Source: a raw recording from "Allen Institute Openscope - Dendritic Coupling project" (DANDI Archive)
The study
The collection tests predictive-coding ideas by asking whether coupling between apical dendrites and cell bodies of pyramidal neurons depends on how well visual input matches predictions. Awake head-fixed mice, habituated to Gabor-patch sequences and natural movies, later saw violations of these patterns while free to run on a wheel.

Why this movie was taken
It is one of many recordings, not chosen for what it shows, and may be uneventful. Male mouse 690226 (Cux2-CreERT2;Camk2a-tTA;Ai93, 162 days old), posteromedial visual area. Layer 2/3 pyramidal neurons express GCaMP6f (two-photon; brighter when calcium rises with activity). Two planes were recorded simultaneously: left, nominal 38 µm, aimed at apical dendrites (may include upper somata); right, nominal 154 µm, aimed at cell bodies. Contrast is fixed, but set separately per panel; a bright cell can ghost at the same spot in the other panel. Denoised and motion-corrected; three raw frames (9.5 Hz) averaged per frame, about 0.3 s apart, 0 to 50.11 s. No scale. Movies: 'worms' forward 0.8-9.8 s; 'flower' forward then reversed 10.8-19.8 s; 'worms' reversed 20.8-29.8 s; 'Touch of Evil' forward 30.8-39.8 s; 'flower' forward 40.8-49.8 s; blank screen between. Mean running speed 0 cm/s throughout.

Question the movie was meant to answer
Which structures at each depth change brightness, when relative to the movies, and do changes in the two planes go together?

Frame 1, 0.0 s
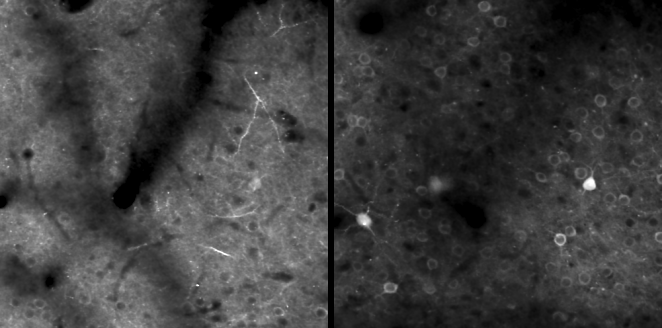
The system is a patch of superficial cortex in the posteromedial visual area, where layer 2/3 pyramidal neurons receive visual drive largely on their basal and perisomatic dendrites, while their apical tufts in layer 1 collect feedback from other areas. Calcium enters as these cells spike, and also during local dendritic events, so GCaMP6f can report both compartments. The experiment asks whether tuft and soma signals rise together or separately as familiar movies are played forward or reversed.

In the shallow plane, a few dendrites stand out from a haze of fine processes, including a forked one beside a large vessel. Vessels are dark because they lack GCaMP and absorb light; the dark profile at a similar spot in both planes is probably one vessel diving. In the deeper plane, most somata are rings because GCaMP stays out of the nucleus. A few are filled, one with radiating dendrites, suggesting strong expression, perhaps compromised health, or high calcium. The diffuse patch in the shallow plane directly over the brightest soma is probably its ghost, not a tuft.

The mouse is still and the first movie has not started. One frame cannot separate activity from expression, so this is only a reference, and no dendrite can yet be assigned to a soma.

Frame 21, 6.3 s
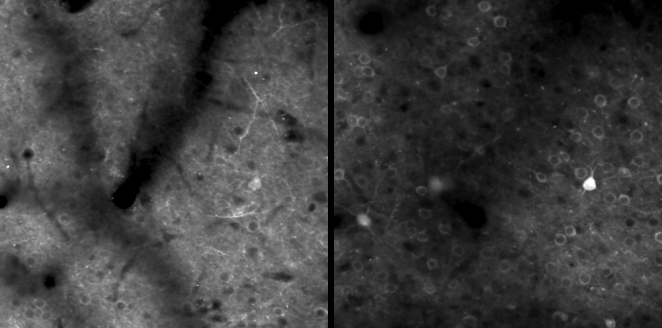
Several neurons are recovering from calcium transients that began before the first movie. The forked tuft dendrite brightens slightly to 0.3 s, still in the blank, then falls; a short dendrite below it, two deep ring-shaped somata and the filled soma with radiating dendrites are also dimmer by 0.9 s, and most fade further by 2.2 s. This fits calcium clearance and GCaMP6f decay after spiking. Because these rises preceded movie onset at 0.8 s, "worms" cannot have caused them. The filled soma's brightness was therefore partly activity, though it stays filled, suggesting strong expression too.

During "worms", activity is sparse, and some of it pairs across planes. At 1.3-1.6 s a lower-left deep soma fires with its horizontal dendrites while shallow processes almost directly above it rise in the same frames. At 5.4-5.7 s, beaded deep processes light up; they converge on a blurred soma by the dark vessel, not on the filled soma, which does not brighten. Short shallow branches over the blurred soma rise with them. They are probably not ghosts, because the deep plane shows little change at those exact spots. One neuron's dendrites and overlying tuft is the simplest reading, but no trunk is visible. The brightest soma is active then too: its rim and its ghost brighten although its centre is near saturation.

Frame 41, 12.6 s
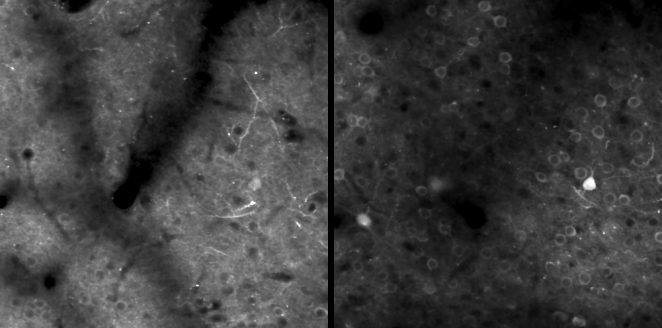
The forked tuft dendrite fires a brief, modest calcium event soon after "flower" begins. From 11.3 s, about half a second after onset, and most strongly at 11.7 s, both arms, the fine beaded twigs beside it and the branching dendrite above brighten together, as strongly as at 0.3 s; by 12.6 s they are near baseline. Such branch-wide signals could come from back-propagating spikes or a dendritic spike spreading through the tuft. One trial cannot show that "flower" drove this.

The filled soma and its proximal dendrites also brighten at 11.3-11.7 s, but they did so more strongly near 7.6 s without the fork, and they lie far from it laterally, so shared timing is weak evidence for one cell. A better pairing appears beside the brightest soma: at 11.7 and again at 12.6 s a blurred deep soma and its radiating dendrites light with short shallow branches above them, as expected of one neuron's soma and tuft.

Late in "worms", at 9.1-9.5 s, a deep ring-shaped soma with short dendrites and a shallow soma flash and fade by 10.4 s. The brightest soma's rim and ghost also rise while fine shallow dendrites fan out near that ghost, but several cells could contribute to the fan.

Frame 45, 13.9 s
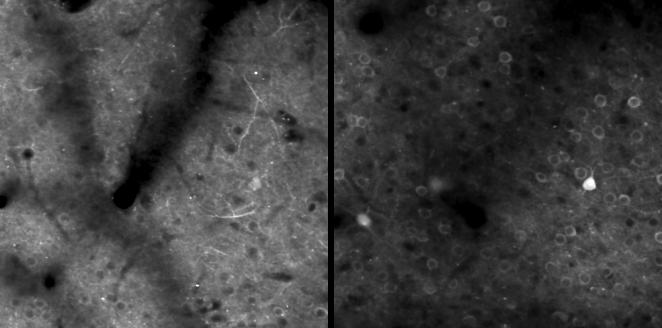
Activity passes to another small set of neurons about three seconds into "flower". The blurred deep soma beside the brightest one, its oblique dendrites and the shallow branches above it were active at 12.6 s and mostly fade by 13.2 s, together in both planes, as expected when one cell's brief event ends. At 13.2 s a thin process crossing the short dendrite lights up, then fades within two frames.

From 13.5 s a different shallow arbor begins to fill with calcium on the far side of the large vessel. By 13.9 s a curved dendrite, a straight one and a thin horizontal process brighten together and point toward a common centre, so they probably belong to one neuron. A single dendrite that runs close to the upper branching dendrite rises at the same time. A deep ring-shaped soma toward the upper right also brightens by 13.9 s, probably from a few spikes, but it lies far from this arbor, so shared input to different cells is as plausible as soma-tuft coupling.

The forked dendrite and the upper branching dendrite both stay near baseline, so nothing here separates the two branches that rose together at 11.7 s.

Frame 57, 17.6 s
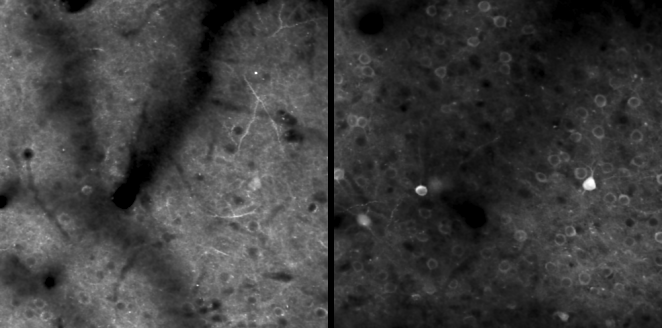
A whole shallow arbor reaches its peak about four seconds into "flower". At 14.8-15.1 s the curved, straight and horizontal dendrites across the large vessel brighten together, radiating from a blurred centre that is probably their trunk or a soma just out of focus, and the single dendrite near the upper branching one follows the same course. All are fading by 15.8 s. If the halves are equal, reversal falls near 15.3 s, so this event began in the forward half; one pass cannot show that the movie drove it, and no deep soma follows the same time course.

Cell bodies then take over. In the deep plane, the ring-shaped soma beside the dark vessel rises from 16.4 s, peaks at 17.3 s and stays bright at 17.6 s, suggesting a burst or continued spiking. Two somata across the vessel flash at 16.7-17.0 s and mostly fade by 17.6 s, so they probably fired fewer spikes. A left-edge soma lights with fine arcing processes over the same frames.

The faint shallow ring directly above the persistent soma is probably its ghost. A separate shallow soma near the lower left flashes at 17.0 s with no deep counterpart, so that signal is probably its own. Dendrites also act without a matching soma: a beaded cluster below the brightest deep soma lights at 15.8 s, and a shallow branch at the left edge near 16.4 s.

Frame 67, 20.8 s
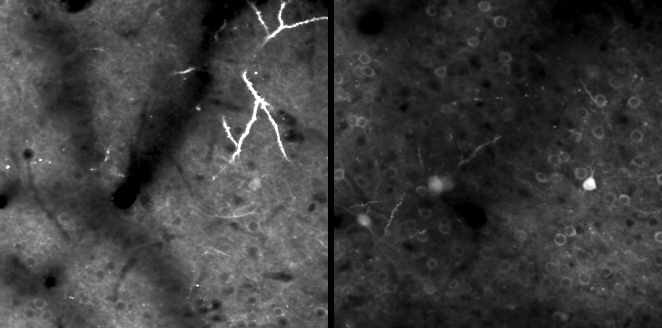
One neuron's tuft produces the strongest calcium event so far. The forked dendrite, its spiny-looking side branch and the upper branching dendrite brighten slightly at 20.2 s, are already very strong at 20.5 s and peak at 20.8 s. A curved dendrite across the large vessel joins in, a faint segment partly bridges fork and upper dendrite, and the branches point toward a faint, blurred glow at the vessel's edge, probably their trunk or a soma out of focus. They are therefore probably one arbor. A tuft-wide dendritic spike or a burst of back-propagating spikes could explain the event. The rise began in the blank, before "worms" reversed, though the movie onset could have added to the peak.

In the deep plane, the blurred soma by the dark vessel brightens with the beaded processes that converge on it at 18.0-18.3 s and again at 20.5-20.8 s. Both times the same short shallow branches directly above it light too, as at 5.4 s, so this cell's soma and tuft probably act together. It lies far from the fork, and at 18 s it fired without it, so their coincidence at 20.8 s does not make them one cell. The thin deep line directly under the fork is probably its ghost.

Earlier, the ring-shaped soma largely fades by 18.3 s, and lower-left shallow processes flash at 19.2 s.

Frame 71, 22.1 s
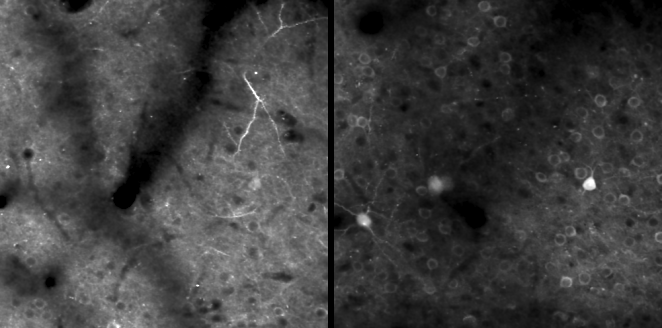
The tuft event is ending as calcium is cleared and GCaMP6f releases it. From 21.4 s the fork, its side branch and the upper branching dendrite fade together, fitting one arbor. The thin side branch and right arm dim first while the thicker stem stays bright, probably because thin dendrites clear calcium faster, though the stem may also have been further above display saturation. The deep beaded processes by the dark vessel also fade, supporting shared timing but not a physical connection.

As the tuft declines, other deep cells become active. The filled soma brightens by 21.4 s, and by 22.1 s its radiating dendrites stand out, so soma and proximal dendrites act together while the nearby oblique beaded process fades. Two ring-shaped somata, near the left edge and upper right, flash at 21.4 s, and a lower-right soma brightens by 22.1 s. These somata rise soon after reversed "worms" begins, so an onset response is possible, but one trial cannot establish it.

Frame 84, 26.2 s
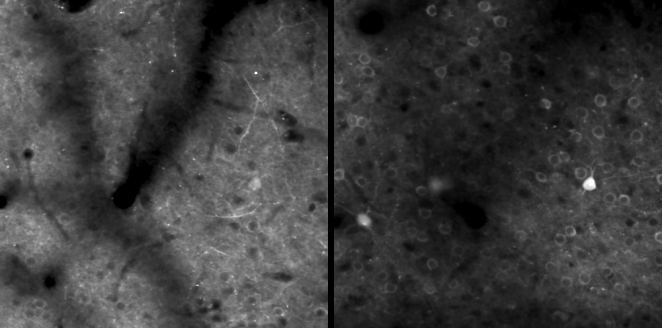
The system returns to sparse, brief activity as the large tuft event ends. The fork and upper branching dendrite dim quickly until about 23.3 s, then slowly toward baseline, fitting calcium clearance and GCaMP6f decay with no new strong event. The filled soma peaks at 22.4 s, then its dendrites and the blurred soma by the dark vessel fade. The lower-right soma stays bright at 22.7 s but has faded by 23.3 s, so any onset response was short.

At 23.0-23.3 s, the beaded cluster below the brightest deep soma, also active at 15.8 s, lights up with a long oblique process, while that soma shows no clear change. This could be dendrite with active spines or an axon with boutons. A soma at the lower edge flashes too, but no branch joins them.

In the shallow plane, a thin dendrite between the upper branching dendrite and the fork flashes at 24.9 s without either rising, as it did at 8.5 s. It passes beside the fork's tip, whereas the bridging segment at 20.8 s led toward the blurred glow by the vessel, so it is probably a different neuron's process and says little about whether fork and upper dendrite are one arbor. At 25.5 s, a small deep soma and shallow beaded processes across the vessel activate together, but far apart, giving no evidence of soma-tuft coupling.

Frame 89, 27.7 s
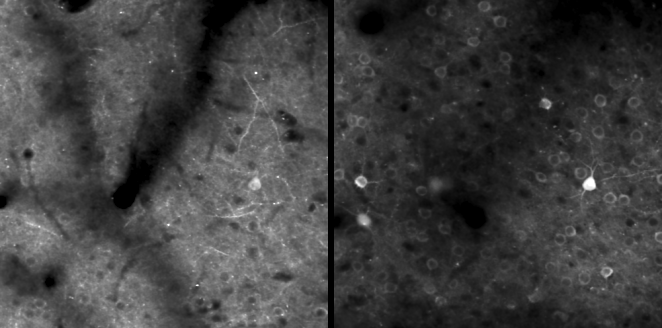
Several neurons become active almost together, breaking the sparse turn-taking. The filled soma fires briefly at 26.5 s. Then three deep somata rise at 27.4 s and are still bright at 27.7 s: a ring-shaped cell above the filled soma, an upper-right cell that had just faded from an earlier transient, and the lower-right one. The first also shows proximal dendrites, so calcium rises in soma and dendrite, probably from a short burst. The filled soma does not join them.

The brightest soma's radiating dendrites, including a long one running to the field's edge, stand out by 27.7 s. Its shallow ghost also brightens, so the soma is active despite apparent saturation.

In the shallow plane, a long dendrite in the lower-left region and fine processes around the brightest soma's ghost rise over the same frames; some of the shallow rings are ghosts of the active deep somata. The fork and the upper branching dendrite brighten by little more than the haze around them, so they are not convincingly part of the event. Near-simultaneous firing of scattered somata favours shared input or network state over one soma-tuft pair. It comes over six seconds into reversed "worms", so it is not an onset response; particular movie content could have triggered it.

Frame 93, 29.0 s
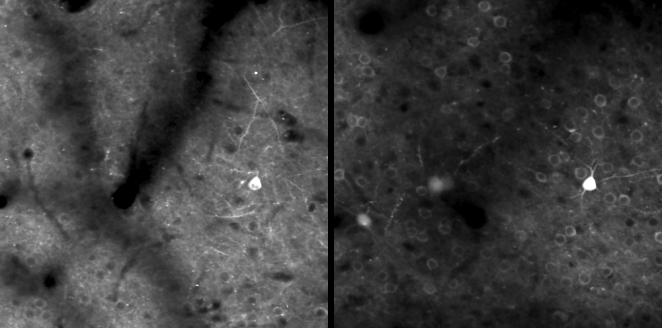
The near-synchronous event breaks up, and different cells take over before reversed "worms" ends. The three deep somata fade and are near baseline by 28.7 s, and the lower-left shallow dendrite dims too, fitting brief bursts followed by calcium clearance.

The brightest soma fires twice. Its radiating dendrites and the long process leaving it brighten together at 28.0 s, dim together by 28.7 s and begin to rise again at 29.0 s, when the soma's ghost jumps. This shared course makes the long process one of its own dendrites, probably basal. Other oblique processes at the right edge light only around 28.0 s and probably belong to another cell. The first burst barely lit the shallow neurites around the ghost; by 29.0 s a spot and fine processes there begin to brighten without a comparable change at the same places below, so they are probably real shallow dendrites.

By the dark vessel, beaded processes emerge from about 28.4 s and brighten with the blurred soma through 29.0 s, and the short shallow branches above them rise in the same frames. This repeated pairing strengthens the view that one neuron's soma, deep dendrites and tuft are active together. The fork shows no matching rise, weakening the link suggested by their coincidence at 20.8 s.

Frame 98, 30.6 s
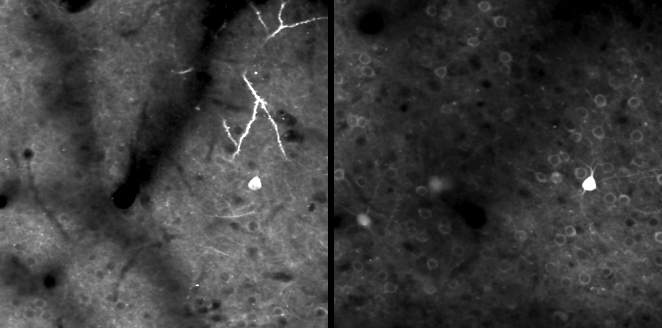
The brightest deep neuron fires its strongest burst yet, giving good evidence for soma-tuft coupling. By 29.3 s calcium fills its radiating dendrites. In the same frame, short shallow dendrites around its ghost light up where the deep plane hardly changes, and both sets have largely faded by 30.3 s. The shallow pieces are probably its own apical branches. The weaker burst at 28.0 s reached a bit under half this size in the deep dendrites but only about a seventh in the shallow ones, so the tuft is recruited disproportionately by strong bursts. That fits back-propagating spikes that spread fully only at high frequency, or a dendritic spike that engaged the soma. At three frames per second the order cannot be resolved, and no trunk is visible between planes. The beaded processes by the dark vessel meanwhile fade.

A separate tuft event follows in the blank. The fork and its side branch rise slightly at 30.3 s, then very strongly by 30.6 s with the upper branching dendrite and the curved dendrite across the vessel. This again supports one wide arbor. No deep soma clearly matches: a small one beside the brightest soma flashes at 30.3 s but is already dimming at 30.6 s, so the parent probably lies between the planes, near the blurred spot where the branches converge. As at 20.8 s, the rise starts just after a movie ends, perhaps an offset response or chance.

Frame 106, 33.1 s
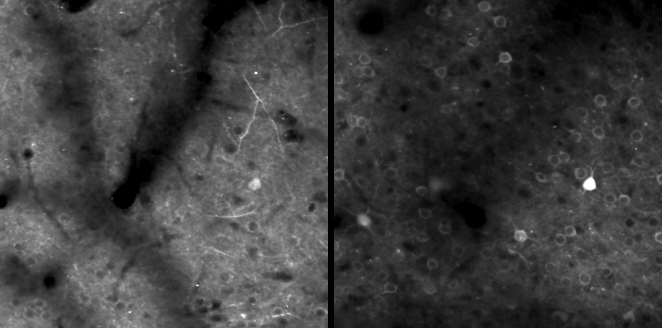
The large tuft event peaks and then ends as calcium is cleared. The fork, its side branch and the upper branching dendrite are brightest at 30.9 s, when a tapering segment of the upper dendrite points toward the fork's tip, modest support for one arbor. All then decay together to near baseline by 32.8 s, the thin side branch and right arm dimming ahead of the stem, as after 20.8 s. The event began before "Touch of Evil" started at 30.8 s, so the movie cannot have triggered it. The brightest soma's ghost and the blurred soma by the dark vessel also fade, so both cells are quieting.

Sparse turn-taking resumes. At 31.5 s the ring-shaped soma above the brightest one and its proximal dendrite flash as shallow branches farther below light up. These are laterally separate, so coupling is not shown. By 33.1 s two other deep somata brighten, one with short dendrites, while beaded shallow processes near the lower edge, already up at 32.8 s, stay active. They too are far apart, and so probably belong to different cells.

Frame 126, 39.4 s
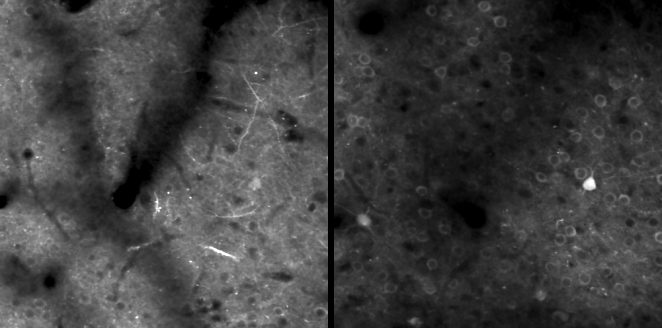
The tuft on the fork fires another strong calcium event, this time in mid-movie. From 35.0 s, peaking at 35.3 s, the fork, its side branch and the upper branching dendrite brighten together, then fall to near baseline by about 36.2-37.2 s, supporting one arbor or tightly shared input. Coming over four seconds into "Touch of Evil", this event weakens my suggestion of an offset response. The filled soma gives a small transient that starts one frame earlier, at 34.7 s, and peaks at 35.0 s, but it stayed quiet when the fork ignited at 20.2 and 30.3 s and lies far away, so it is not a consistent partner. The brightest soma's ghost does not jump, so the parent is probably out of focus, or the spike stays in the tuft.

Other dendrites then take over. Thin processes crossing the fork's territory brighten from 37.2 s, are stronger at 38.4 s and fade by 39.4 s while the fork changes little, so they probably belong to another neuron. By 39.4 s a straight dendrite farther below, already slightly up at 38.4 s, and a knobbly segment beside the vessel's end are strongly active. Two somata near the lower edge of the deep plane brighten then too, but lateral separation makes coupling unproven. Elsewhere, single deep somata flash briefly at 34.0, 36.2 and 37.2 s.

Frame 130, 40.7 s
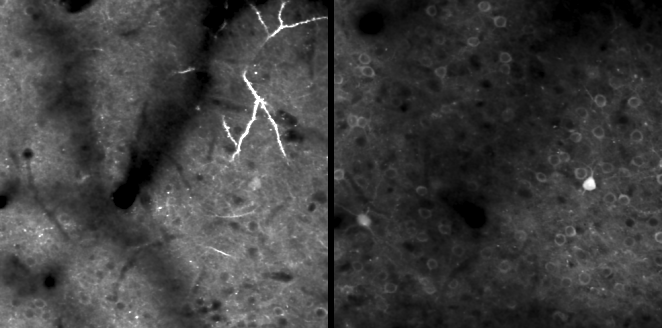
The tuft on the fork fires another very strong calcium event, again in the blank after a movie. It is near baseline at 40.0 s, but by 40.3 s the fork, its side branch and the upper branching dendrite light up together, and the signal strengthens and shows spiny-looking outlines by 40.7 s. The rise comes about half a second after "Touch of Evil" ends and before "flower" starts, as at 20.2 and 30.3 s. Three consecutive movie ends revive the offset response I played down at 39.4 s, although none was noted after the first movie and the tuft also fires mid-movie.

The curved dendrite across the vessel rises in step, and a faint segment again points from the upper dendrite toward the fork, favouring one wide arbor or shared input. No deep soma matches: an upper-left ring-shaped cell flashes at 40.0 s but is fading as the tuft ignites, and the brightest soma's ghost stays steady. The parent soma is probably outside the plane, or the spike is confined to the tuft.

Meanwhile the straight dendrite, knobbly segment and lower-edge somata fade.

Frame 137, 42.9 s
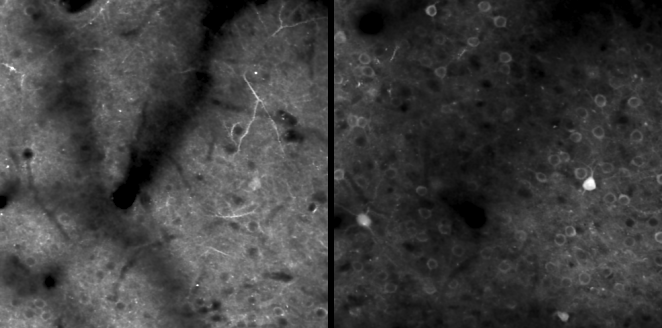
The tuft event on the fork is prolonged into "flower", then ends. Unlike earlier events, which peaked in a frame or two, the fork and upper branching dendrite hold a plateau from 40.6 to 41.3 s, and the side branch climbs slightly to its maximum at 41.3 s, half a second after onset. Calcium entry therefore continued, perhaps helped by the new movie, though saturation limits the comparison. The branches then fade together by 42.9 s, thin arms ahead of the stem. The blurred glow where they converge peaks a little later, at 41.6 s, and outlasts them at 42.5 s, as expected of a larger trunk or soma just out of focus.

The filled soma and its radiating dendrites brighten by 41.3 s and peak near 41.6 s; the dendrites clear first and the soma is still partly raised at 42.2 s, probably after a short burst. It also rose within a second of the first "flower" and reversed "worms", so an onset response is now more plausible, though it also fires mid-movie.

Deep ring-shaped somata near the top and left edge then flash in turn, joined by a lower-edge cell at 42.5-42.9 s. At 42.5 s, upper-left beaded processes around a blurred soma activate with a shallow left-edge branch nearby, as they did at 1.3 s. Repeated pairing suggests one neuron, although no trunk is visible. The thin loop emerging beside the fork's side branch may be another neurite.

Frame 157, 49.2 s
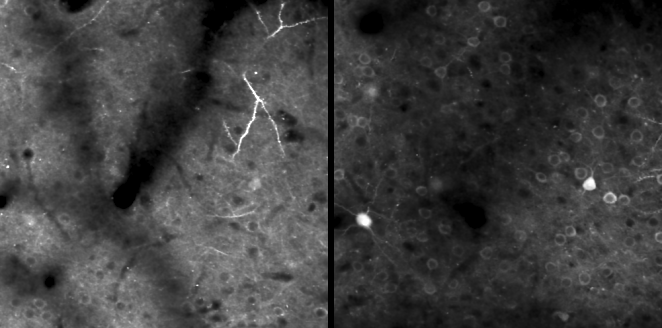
A shallow neuron repeats its response to "flower", and other cells then burst. The arbor across the large vessel, quiet since the first "flower", rises from 43.5 s, peaks at 44.7-45.1 s and fades by about 46 s; the single dendrite near the upper branching one follows it. Both passes of the forward segment peak about four seconds after onset, the best evidence here for a movie-locked response, though two passes are few.

At 46.3 s the blurred vessel cell fires in both planes. So does the blurred upper-left soma: it and its beaded processes light with the shallow left-edge branch and a long oblique dendrite, then again more strongly at 47.9-48.5 s, supporting soma-tuft coupling.

From 47.6 s the filled soma and its whole basal arbor flood with calcium, probably during a burst that back-propagates. Short shallow branches around its ghost rise in step, far more than the deep plane does at those spots, and its weaker event at 41.6 s hardly lit them. Only strong bursts may engage its tuft; in layer 5 cells too, many somatic events attenuate before the tuft [PMC6974354]. By 49.2 s the dendrites have mostly cleared while the soma stays bright.

The fork and upper branching dendrite start at 48.2 s and peak at 48.8 s. This precedes the movie's end, weakening an offset response. A ring-shaped soma beside the brightest one fires at 49.2 s, after the fork's peak, so it is a poor candidate parent.

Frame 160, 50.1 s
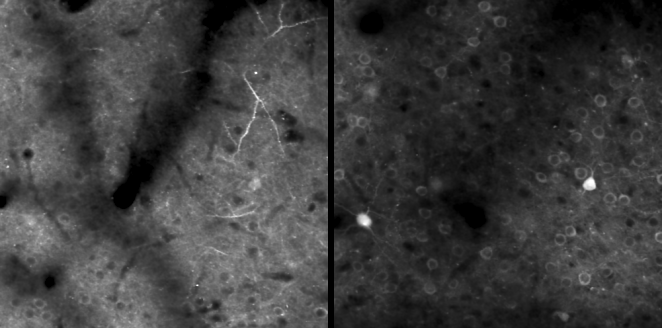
The tuft event on the fork ends as calcium is cleared, with the fork, its side branch and the upper branching dendrite dimming together while the stem stays brightest. This again favours one arbor or tightly shared input. The ring-shaped soma beside the brightest one fades too, though it is still above baseline at 50.1 s. Because it fired only after the fork had peaked, and earlier fork events lacked it, it is probably a different cell. The right-edge beaded processes of the deep plane fade with it, and the filled soma declines only slowly.

As "flower" ends at 49.8 s, a lower-right ring-shaped soma and a blurred upper-right cell brighten by 50.1 s, continuing the turn-taking. The fork does not re-ignite, but recording stops before the roughly half-second delay seen after earlier movies, leaving an offset response untested. Overall, soma-tuft coupling is well supported for cells whose deep dendrites and overlying shallow branches fired together repeatedly, such as those by the dark vessel and at the upper left, and plausible for the brightest and filled neurons in their strongest bursts. It remains unproven for the fork, whose parent is probably out of focus between the planes.

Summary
Layer 2/3 pyramidal neurons receive much visual drive near the soma and feedback from other areas on their tufts; GCaMP6f reports the calcium that spikes or local dendritic events admit. Here, most cells stayed quiet while small, changing sets fired briefly. A ring-shaped soma stayed bright at 17.0-17.6 s, three deep somata rose almost together at 27.4-27.7 s, the brightest soma burst with its dendrites near 29.3 s, and the filled soma rose repeatedly, most strongly from 47.6 s.

The forked tuft dendrite was the most striking structure. With the upper branching dendrite, it peaked modestly at 0.3 and 11.7 s and strongly at 20.8, 30.9, 35.3, 41 and 48.8 s. Their shared timing, and convergence on a blurred glow beside the large vessel, favour one wide arbor. A second shallow arbor, across that vessel, fired only at about 15 and 45 s, so layer 1 was not driven as a whole.

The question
This movie answers the question partly. Tuft dendrites, beaded processes and a few somata change in the shallow plane; ring-shaped and filled somata with their dendrites change in the deep plane.

Changes in the two planes do go together for several cells. The blurred neuron by the dark vessel lit with short shallow branches directly above it at 5.7, 7.2, 18.0, 20.8, 29.0 and 46.3 s, and the upper-left neuron paired with shallow branches at 1.3, 8.2, 42.5, 46.3 and 48.2 s. These branches are not ghosts of deep structures at the same spots. The brightest and filled neurons lit nearby shallow branches mainly in their strongest bursts. The fork had no consistent deep partner. Trunks are not visible, and three-per-second sampling hides the order.

Timing by movie is suggestive. Only the forward start of "flower" ran twice, and the second arbor peaked about four seconds into both passes. The filled soma rose within a second of three of the five onsets. Three strong fork events began in blanks, but two did not.

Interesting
The fork does not need a movie. In another recording of this mouse and area, 20 days earlier, the same fork, upper and curved dendrites fired together during a blank screen, then at irregular intervals during Gabor patches. This argues against a fixed nine-to-ten-second rhythm. Shared input, arousal or intrinsic bursting could explain it; pupil tracking, and a plane focused on the glow beside the vessel, would help.

Strong bursts recruited tufts disproportionately. In layer 5 neurons, about 40% of somatic events attenuate before the tuft, probably because low-frequency back-propagating spikes fail [PMC6974354]. Whether layer 2/3 cells share this rule could be tested with volumetric imaging of single traced neurons.

During decay, the fork's thin arms dimmed before its stem. Where the display was unsaturated, arms decayed over about 0.5-0.7 s and stem over 0.8-1.0 s after the 35.3 and 48.8 s events, but not clearly after the two largest, so faster clearance from thin processes is probable, not proven.

Two deep somata were persistently filled, yet showed transients. Strong expression may explain this; their health is uncertain.

